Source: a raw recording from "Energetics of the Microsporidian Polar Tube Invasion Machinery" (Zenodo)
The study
Live spores of the microsporidian Anncaliia algerae are filmed in a polar tube firing (germination) assay. The medium contains 0, 0.5, 1, 2, 3 or 4% methylcellulose, a thickener that raises viscosity; 0% is the control.

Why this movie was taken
It is one of many clips collected across these conditions to record spores firing their polar tubes. One greyscale transmitted-light channel; the exact contrast method is uncertain. There is no fluorescent marker: brightness reflects refraction and focus. 281 frames, 7.59 ms apart (about 132 per second), 0 to 2.12 s; 0.1524 µm per pixel, field 65.2 by 55.2 µm. Time 0 is only the clip start; the germination trigger, its timing and the temperature are unknown. The authors cropped in space and time around one spore, but other spores and their tubes may be in view, and the target spore is not marked. The whole field sits in a different position in the first and last frames, for an unstated reason, so a shared shift need not be spore movement. All frames are kept, with light smoothing and a fixed contrast curve that boosts faint detail.

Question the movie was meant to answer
How does a spore's polar tube behave over time in medium of this viscosity?

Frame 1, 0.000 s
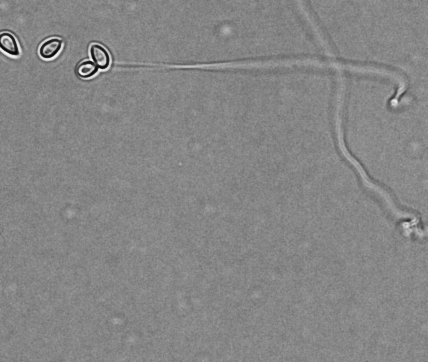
These are spores of *Anncaliia algerae*, a microsporidian parasite that must get its contents into a host cell. Each walled spore, about 3–4 µm long here, normally stores a coiled polar tube anchored at its apical end, along with the infectious sporoplasm and a posterior vacuole. In current models from other work, germination builds pressure in the spore, the wall breaches at the apex, and the tube turns inside out as it shoots forward, extending at its tip. The nucleus and sporoplasm are then squeezed through it, all within about a second or two. Thickened medium should raise drag on the growing tube, so the experiment asks where the spore spends its energy and whether firing slows, shortens or fails in 1% methylcellulose.

At clip start, at least two tubes have already been extruded. One runs more than 40 µm from beside the touching pair of spores, probably from one of them, and ends in a hook with a refractile dot, which could be its tip, emerging cargo or a segment turned along the optical axis. A second tube crosses it and ends in a crumpled, refractile knot; its spore lies out of view. Their broad, faint stretches are probably out of focus rather than swollen. One frame cannot show whether either tube is still growing, or which spores remain unfired.

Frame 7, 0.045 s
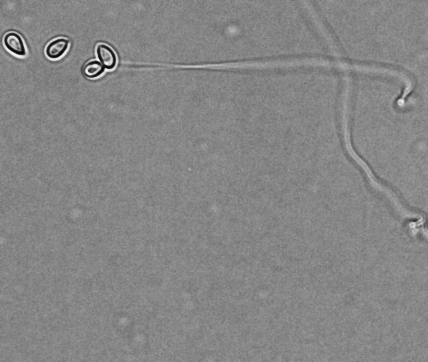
Neither visible tube is measurably extending during these 45 ms. The spores, the hooked tube, its refractile end and the crumpled knot all move about 1 µm together, so the hook stays the same distance from the touching pair and the bends keep their shape. This shared shift says nothing about firing, as the whole preparation or the view could have moved.

In other recordings, tubes in rapid extension reach roughly 100 µm/s or more, which would add several micrometres in this time. The hooked tube is therefore either finished, stalled or creeping too slowly to detect; drag from the thickened medium could cause a stall, but this interval cannot separate these possibilities.

No bulge of cargo visibly travels along either tube, and the refractile dot does not enlarge or detach. Sporoplasm transport could still be under way or already over. The spores keep their outlines, and none starts a new tube.

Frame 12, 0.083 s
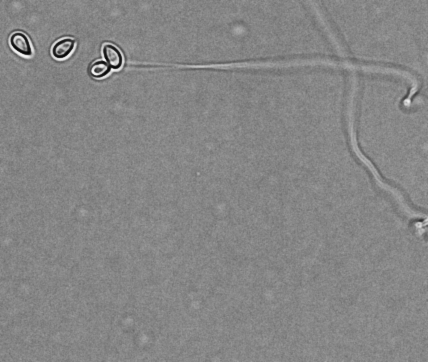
The extruded tubes still do not visibly grow. Both shift with the spores by about another 1 µm, while the hooked end stays at the same distance from the touching pair to within 0.1 µm. Over the 83 ms so far, that limits any steady advance of this end in the focal plane to about 1 µm/s, far below rapid firing, although growth along the optical axis would escape this measure. A completed or arrested tube is now more likely than one in fast extension.

Most out-of-focus particles make the same shift, which favours movement of the view or whole preparation over a spore pulling on its tube. One small in-focus speck instead drifts by a further 0.8 µm or so relative to the spores. It has kept the same direction and a speed of about 20 µm/s since the clip began, which is too steady for diffusion and suggests weak flow at its own depth; the medium still lets small objects move.

The spores show no new tube, wall rupture or change in outline, and no cargo visibly moves along the tubes.

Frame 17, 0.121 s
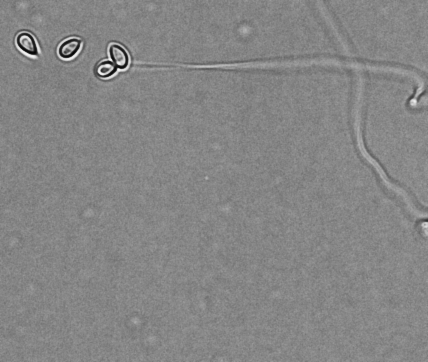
The hooked tube still shows no growth. Its refractile end keeps its distance from the touching pair to within about 0.2 µm while everything shifts together by another 1 µm. Over the whole 121 ms, any net advance in the focal plane would be slower than about 2 µm/s, which further favours a finished or arrested tube over one in active eversion. The crumpled end of the crossing tube is leaving the view and can no longer be judged.

The one place that might be changing is the pointed end of the outermost isolated spore. Late in the interval it looks slightly sharper, with a short bright extension of a few tenths of a micrometre. This could be the first apical protrusion of a germinating spore, but a small focus change could look the same. The spore body keeps its shape, and no tube is clearly resolved, so I would not call this firing yet.

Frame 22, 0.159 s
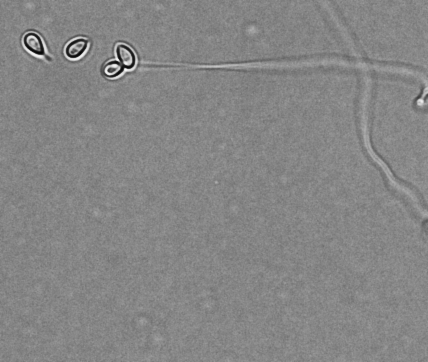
The outermost isolated spore has begun to germinate. A short, thin process now projects from its pointed, apical end, lengthening in successive frames to about 1–1.5 µm along the spore's long axis. This confirms the possible protrusion in the last note. A focus change is now unlikely, because the neighbouring spores keep their appearance and only this apex grows. The wall has probably opened there, with internal pressure starting to turn the polar tube outward. This spore may well be the clip's target.

Extension averages only about 25–30 µm/s so far, well below the peak speeds seen elsewhere. That could reflect a slow opening phase, drag from the thickened medium, or growth partly out of the focal plane. The spore body shows no clear shrinkage, as expected when so little tube has emerged.

The hooked tube shifts with its neighbouring spores and still does not grow, which makes it a useful stationary comparison.

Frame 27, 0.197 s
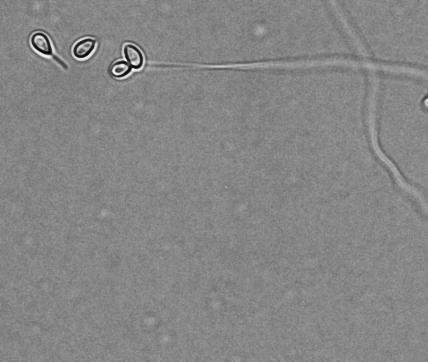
The outermost isolated spore is now clearly firing. Its polar tube, about 1.3 µm long at the last note, reaches roughly 3 µm. After the shared shift is removed, the tip has advanced nearly 2 µm in 38 ms, so average extension has risen to about 50 µm/s from 25–30 µm/s. The increase fits an apical opening that now passes tube more freely while spore pressure drives eversion, though growth tilting into the focal plane could mimic some of it.

The tube stays straight and follows the spore's long axis, with no bend or buckle, so drag in 1% methylcellulose is not visibly deflecting it at this short length. The spore keeps its spacing from its unfired-looking neighbour, showing no measurable recoil; it is probably stuck to the glass or held by the viscous medium.

The spore body shows no clear shrinkage, and no cargo bulge is visible in the tube. The old hooked tube remains static, but its end is leaving the view.

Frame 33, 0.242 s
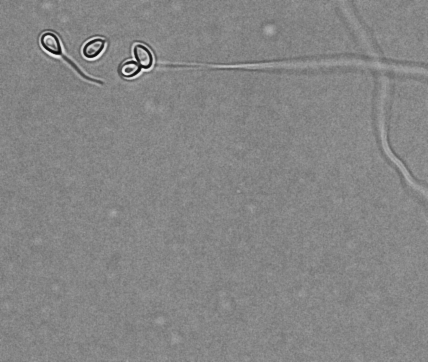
The firing spore's tube everts in a burst and then slows sharply. Relative to its spore, the tube grows from about 3 to nearly 8 µm in 45 ms, averaging roughly 100 µm/s. Most of that comes in the first 30 ms, with a brief peak near 220 µm/s; over the last 15 ms the visible tip advances only about 0.8 µm, or 50 µm/s.

At about 4.5 µm from the apex the tube has turned toward the touching pair. The bend stays nearly fixed while the part beyond it lengthens, which supports eversion at the tip: the tube already laid down stays put. Drag, uneven contact with the glass or a curve inherited from the coil could have caused the turn.

The slowing could reflect drag or internal friction meeting the driving pressure, or the tip growing out of the focal plane. The spore shows no clear shrinkage or recoil, and no cargo is visible in the tube. The other spores and older tubes remain inactive.

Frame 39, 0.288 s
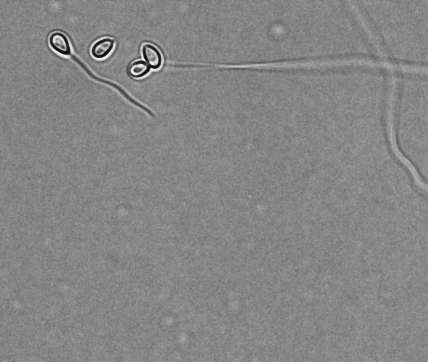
The firing spore has resumed fast eversion, roughly doubling its tube from nearly 8 to about 16 µm in 45 ms, an average near 175 µm/s relative to the spore. The slowing in the last note was therefore brief, so the driving pressure had not run out. Advance remains uneven, with spurts above 200 µm/s separated by a slower step, and it eases again to about 130 µm/s at the end; part of that variation may be growth out of the focal plane.

The tube also makes a second turn, away from the touching pair, about 8–9 µm from the apex and close to where the tip had slowed. Perhaps local resistance held the tip and redirected it, though a curve inherited from the coil fits too. Both bends keep their places as new tube appears beyond them, strengthening the case for eversion at the tip.

The spore shows no clear shrinkage or recoil, and no cargo bulge is visible. At this length, 1% methylcellulose has not prevented rapid extension. The other spores and older tubes stay inactive.

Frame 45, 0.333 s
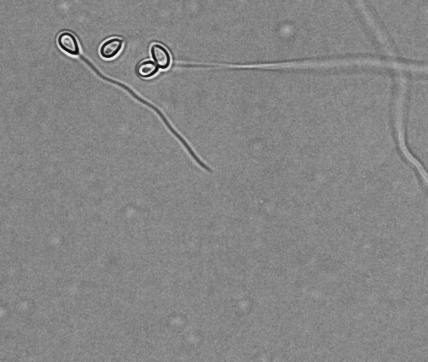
The firing spore is still everting its tube fast, taking it from about 16 to 27 µm in 45 ms. Average extension relative to the spore rises to about 250 µm/s, with no pause. Advance stays uneven: roughly 190–200 µm/s at first, briefly near 300 µm/s, then about 260 µm/s. Drag should rise as the tube lengthens, so the lack of progressive slowing suggests that driving pressure still comfortably exceeds resistance in 1% methylcellulose.

A third bend forms about 14–15 µm from the apex. The turns now alternate every 5 µm or so, which could be a trace of the former coil seen in projection, though local resistance or buckling during growth remains possible. The older bends hold their places behind the tip, again supporting eversion there.

The long tube stays thin and in focus, with no cargo bulge, so sporoplasm transfer is not yet visible. The spore shows no clear shrinkage or recoil, and its neighbours remain inactive.

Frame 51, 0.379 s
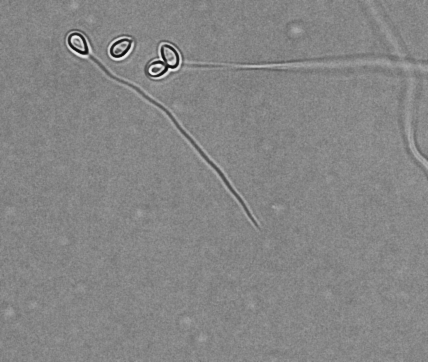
The firing spore sustains fast eversion, carrying its tube from about 27 to 37–38 µm, roughly ten spore lengths. Extension relative to the spore averages about 230 µm/s, close to the last interval, and is steadier: every step falls between roughly 180 and 290 µm/s, with no pause. Marked slowing was therefore confined to the first 16 µm or so, and pressure still outruns drag as the tube lengthens. Eversion adds wall only at the tip, leaving the laid-down tube nearly still, so drag from the medium may rise less than tube length suggests.

The tip turns slightly at about 27 µm, leaving a shallow fourth bend, while the older bends hold their places. Turns are now gentler and farther apart, which weakens the idea of a regular 5 µm trace of the coil.

The spore shows no clear shrinkage, which is expected: assuming a tube about 0.1 µm wide, 38 µm holds only a few percent of its volume. No cargo bulge appears, and the neighbours remain inactive.

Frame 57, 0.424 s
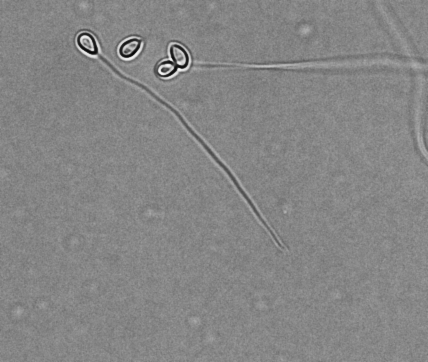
The firing spore's tube has stopped lengthening so fast, at least in projection. It goes from about 38 to 42 µm in 45 ms, averaging near 95 µm/s relative to the spore, down from about 235 µm/s. One fast step comes early; after that most steps are below 100 µm/s, and the last adds very little.

The leading few micrometres also change from a single sharp line to a pale core between two dark edges, much like the out-of-focus stretches of the older tubes. The tip is therefore probably tilting out of the focal plane, so some of its growth is hidden. Real slowing, as pressure falls or the coiled tube runs out, could contribute, but these frames cannot separate the two. The split end is more likely defocus than a branch or arriving cargo.

The nearer bends stay put, and the spore shows no clear shrinkage or recoil. No travelling cargo is resolved, and the neighbours remain inactive.

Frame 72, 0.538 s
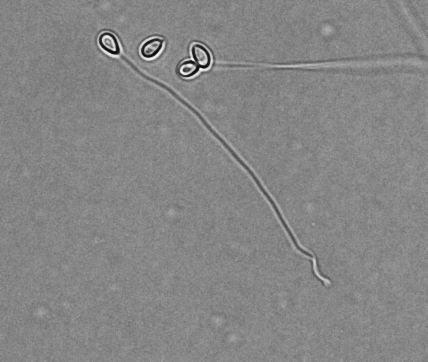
The firing spore's tube is nearing the end of its visible extension, growing from about 42 to 48 µm. Projected tip advance falls steadily from roughly 120 to about 30 µm/s, relative to the spore. The smooth decline favours real slowing, as pressure falls or the stored tube runs out, although growth along the optical axis may still hide some advance.

The tip swerves sharply about 42 µm from the apex, near where the last frame showed it defocusing, and lays down a zigzag. From about 0.485 s the last 4–5 µm barely lengthen; instead, the sharp kink and tip move outward together by over 1 µm. That late shift is not simple tip eversion. A tilted segment may be swinging into focus, or the slowed end being pushed from behind.

The formerly split stretch is now one sharp line, supporting defocus rather than branching. The tip looks slightly thicker and refractile, perhaps from tilt; no sporoplasm is identifiable. The spore shows no clear shrinkage, and its neighbours remain inactive.

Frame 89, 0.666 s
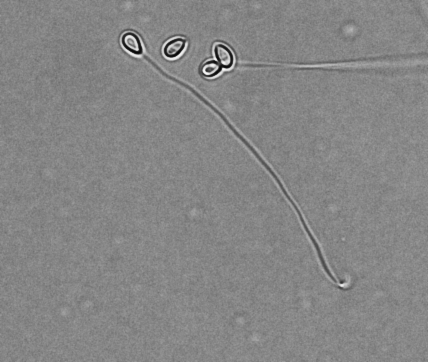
The firing spore's tube no longer clearly lengthens in projection, but its end is being rearranged. The final 4–5 µm beyond the sharp kink fades and shortens, then disappears by about 0.606 s, leaving a small refractile point at the kink. The end has therefore probably tilted along the optical axis, where further growth would be hidden. Because the point forms as that segment vanishes, an end-on tube explains it better than emerging sporoplasm, although cargo cannot be excluded.

The kink, and then the point, moves outward by about 4–5 µm in all relative to the spore, while the bend behind it straightens. The bends of the proximal 30 µm or so hold their places to within about 0.3 µm, so the laid-down tube is not sliding forward from the spore. The in-focus tube gains about 4 µm, close to the length of the segment that vanished. The folded end is therefore probably unfolding as internal pressure straightens it, although eversion at another depth could add to this. By 0.666 s a faint curl surrounds the point, resembling the hooked end of the older tube.

The spore shows no clear shrinkage, and its neighbours remain inactive.

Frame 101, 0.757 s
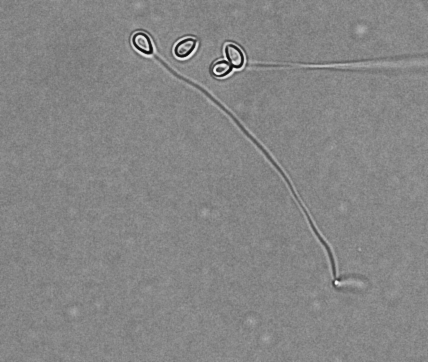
The firing spore's tube probably still holds or is adding length beyond its in-focus end. The faint curl past the refractile point grows into a blurred stretch, from about 1.5 to 5 µm in 91 ms (roughly 40 µm/s in projection), while the in-focus tube loses too little length to account for it. Either the tip is still everting slowly at another depth, or tube hidden end-on is swinging into projection. The blur matches the older tubes' defocused stretches, which again makes the point more likely a steep turn in the tube than emerged sporoplasm, although an out-of-focus droplet at the end cannot be excluded.

The point moves sideways and back by about 2.5 µm relative to the spore, mostly in the first 45 ms, and a bend re-forms some 6 µm behind it. This reversal weakens the earlier idea that pressure was straightening the end; a flexible end pushed against resistance at its tip fits better. The proximal tube keeps its shape, the spore shows no clear shrinkage, and its neighbours remain inactive.

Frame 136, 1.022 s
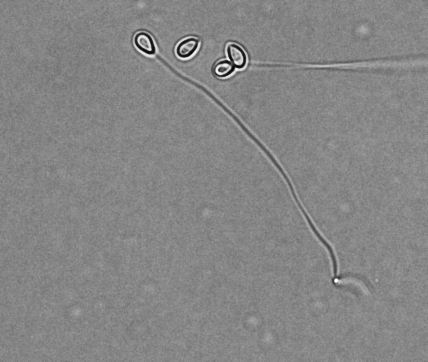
The firing spore's tube is settling: rapid eversion has ended in view, and any remaining extension is slow. After the small shared shift is removed, the in-focus tube and its refractile point stay within about half a micrometre over 265 ms. The blurred stretch beyond the point lengthens only from about 4.5–5 to 5.5–6 µm, roughly 4 µm/s. Driving pressure has probably dropped to balance resistance, or the stored tube has run out, although growth along the optical axis could still hide some advance.

The blurred stretch curves away from the spore, mostly within the first 90 ms, then holds that shape. A nearby speck drifts steadily the same way at about 20 µm/s, which could mean weak local flow, but the other particles do not follow it.

The point neither swells nor detaches, which still favours a steeply turned tube over emerged sporoplasm. Cargo may be passing unresolved; the spore shows no clear shrinkage, and its neighbours remain inactive.

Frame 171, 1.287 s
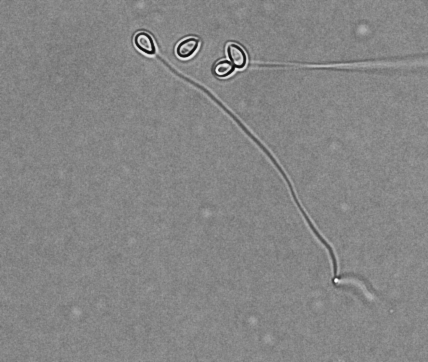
The firing spore's tube is now almost at rest, with its far end changing only slowly. The in-focus tube keeps its bends, and the refractile point stays fixed to within about 0.2 µm. The blurred stretch beyond it gradually lengthens from about 5.5–6 to 6–6.5 µm, roughly 2–3 µm/s in projection. That is about 1% of peak extension speed. Residual eversion near the balance of pressure and resistance could explain this, as could an already finished tip relaxing or tilting into projection; growth along the optical axis remains possible.

The drifting speck continues past the blurred end at a steady 20 µm/s or so, while the tube beside it barely moves. It is therefore neither the tube's tip nor a sign of strong flow dragging the tube, and is probably unrelated to firing.

No droplet forms at the point or the visible end, so sporoplasm release remains undetected. The spore shows no clear shrinkage, and its neighbours remain inactive.

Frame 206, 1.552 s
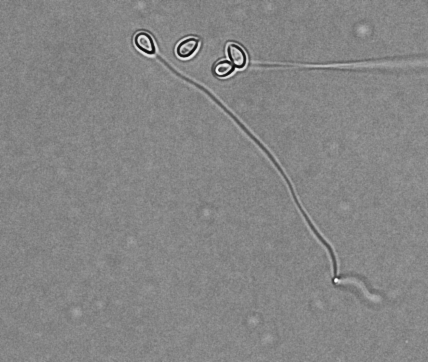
The firing spore's tube is still changing at its far end, most likely through slow residual eversion. The blurred stretch beyond the refractile point lengthens by about 1 µm in 265 ms, to about 7.5 µm, or roughly 3–4 µm/s in projection. The gain is gradual, and the end turns into a new, shallow bend while the curve behind it stays in place. New length appearing beyond a stationary curve fits tip eversion better than a finished tip relaxing or the whole stretch swinging into projection, although a local tilt of the end could still mimic it. A little driving pressure and some stored tube may therefore remain, with the advance not clearly slower than in the last note.

The end may look slightly rounder but becomes no brighter, and no distinct droplet forms, so there is no sign yet of emerging sporoplasm. The in-focus tube and refractile point hold still, the spore shows no clear shrinkage, and its neighbours remain inactive.

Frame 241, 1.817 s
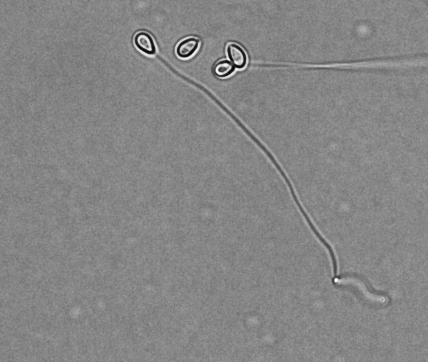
The firing spore's tube is still creeping forward at its far end, where a distinct refractile spot is now forming. The stretch beyond the fixed refractile point gains nearly another 1 µm, reaching about 8–8.5 µm, at roughly 3–4 µm/s in projection. The curves behind the end stay in place, so slow residual eversion remains the best explanation, with pressure only slightly exceeding resistance.

The end becomes rounder and brighter over the last 100 ms or so, and by 1.817 s a small ring with a bright centre has appeared there, well under 1 µm across. This could be the first sporoplasm leaving the tube, which is known from other work to emerge as a droplet at the tip. A tip turning along the optical axis would look similar, as the earlier refractile point probably does, and is just as likely until the spot swells or detaches.

The in-focus tube carries no resolvable cargo, the spore shows no clear shrinkage, and its neighbours remain inactive.

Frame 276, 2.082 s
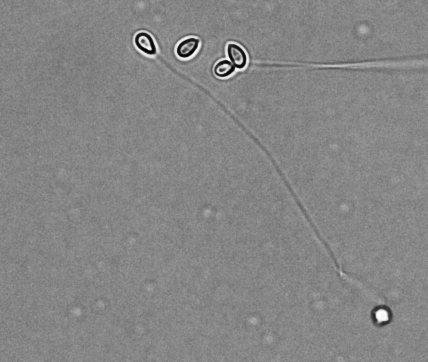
The firing spore has discharged its sporoplasm into the medium. From about 1.86 s a droplet bulges out beside the tube's end, reaches about 3 µm across by 1.946 s, then barely enlarges. Its centre moves about 2 µm off while a narrow neck still joins it to the tip. This outflow settles the last note's doubt against an end-on tube, although a membrane or nucleus cannot be resolved. Firing began about 1.7 s earlier, so 1% methylcellulose did not prevent discharge.

The tube empties from the spore outward. A drop in its contrast passes 10 µm from the apex at about 1.895 s and 35 µm at about 1.932 s, roughly 600 µm/s, most simply the rear of the dense contents going by. The whole tube then dims further as the droplet stops growing, leaving less than half its contrast while the older tube keeps its own. In *Vairimorpha necatrix*, empty tubes are narrower than cargo-filled ones [PMC10931468]. The distal bends relax and the refractile point dims and shifts about 1 µm, supporting a steep turn there; loss of pressure or cargo could slacken the tube.

The spore's outline persists despite the droplet's size, so the wall is probably stiff. In other work the posterior vacuole expands as sporoplasm leaves [PMC10381864]. The spore's interior sharpens slightly from about 1.94 s, but after 2.0 s every spore changes contrast together, so later clearing is no evidence of emptying. The neighbours do not fire.

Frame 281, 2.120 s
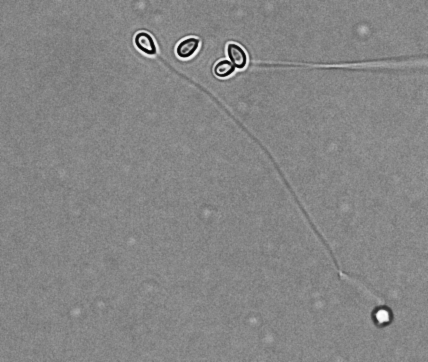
The firing spore and its extruded contents have reached a resting state, at least over these 38 ms. The droplet, presumably sporoplasm, stays a little over 3 µm across and within roughly 0.2 µm of its place beside the tube's end. It neither swells, bursts nor drifts away, so outflow has stopped or become too slow to detect, and something bounds the droplet well enough to stop it dispersing, probably the sporoplasm's own membrane. The tube stays faint, with its steep turn in place, which fits an emptied tube that is no longer being driven.

No host cell is visible, so this was discharge into the medium rather than infection. In this one spore, extension took about half a second in view, followed by more than a second of slow creep before the droplet appeared. Such a wait does not need a thickened medium: the whole process is reported to take about 1.6 s in this species, with a static phase between tube elongation and cargo emergence [PMC10381864], and a 0% control spore in this dataset discharged about 1.2 s after its tube appeared. The neighbours remain inactive.

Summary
An *Anncaliia algerae* spore infects by turning a coiled polar tube inside out under internal pressure and passing its sporoplasm through it. Here the outermost isolated spore opened at its apex at about 0.12–0.16 s. Its tube slowed briefly near 8 µm, then extended at roughly 175–250 µm/s to 37–38 µm by 0.379 s. Laid-down bends stayed put while new tube appeared beyond them, as tip eversion predicts. Visible advance slowed to 48 µm by 0.538 s, partly because the tip left focus. The end then folded and swung, leaving a steep turn with a defocused stretch beyond it that crept at 2–5 µm/s until about 1.85 s. Between about 1.86 and 1.95 s a droplet, presumably sporoplasm, swelled beside the tip to about 3 µm. During this outflow the tube lost contrast from the spore outward and its distal bends relaxed, while the spore kept its outline. Discharge was into medium, with no host cell visible. No neighbour began firing, and the older hooked tube did not visibly grow.

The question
The movie answers partly. In 1% methylcellulose this spore's tube started slowly (0.159–0.242 s), extended fast without progressive slowing up to 38 µm (0.288–0.379 s), decelerated (0.424–0.538 s), crept for about a second (0.757–1.817 s) and ended with a droplet (2.082–2.120 s). The visible tube reached about 54 µm in projection. Viscosity at this level therefore did not prevent rapid extension or discharge in this spore. Late speeds and true length are lower bounds because the end tilted out of focus. A 0% control spore from the same dataset went through the same stages: a slow start, fast extension near 220 µm/s, a crumpling, creeping end, and a droplet about 1.2 s after its tube appeared. This spore took about 1.7 s, but another in 1% took about 1.2 s. So few spores cannot show whether methylcellulose changed speed, length or delay.

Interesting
1. Discharge came more than a second after fast extension, then filled the droplet within about 90 ms. Cargo may wait for the tip to open or for a plug to clear. The delay is certain in view and also occurs in the control spore, so it is probably part of normal firing; a static phase before cargo emerges is described in other work [PMC10381864]. Its cause is unknown. Labelling nuclei and tube and imaging in three dimensions would show where cargo waits.

2. The droplet rivals the spore in size, yet the spore does not visibly shrink. Water may enter the spore, or the sporoplasm may swell outside. This is moderately sure, since diffraction blurs the droplet's edge, though isolated *Nosema bombycis* sporoplasms are about 3.6 µm across [PMC7021473]. Volume measurements with a membrane dye, a fluid-phase tracer and varied osmolarity could separate these.

3. The tube fades as a front that runs from the spore toward the tip at roughly 600 µm/s, probably the rear of the sporoplasm passing. The order is clear here and appears in the control spore too, and the older tube keeps its contrast, so focus does not explain it. Whether the tube empties, narrows or both is a guess. Quantitative phase imaging and electron microscopy of tubes fixed before and after discharge would test it.

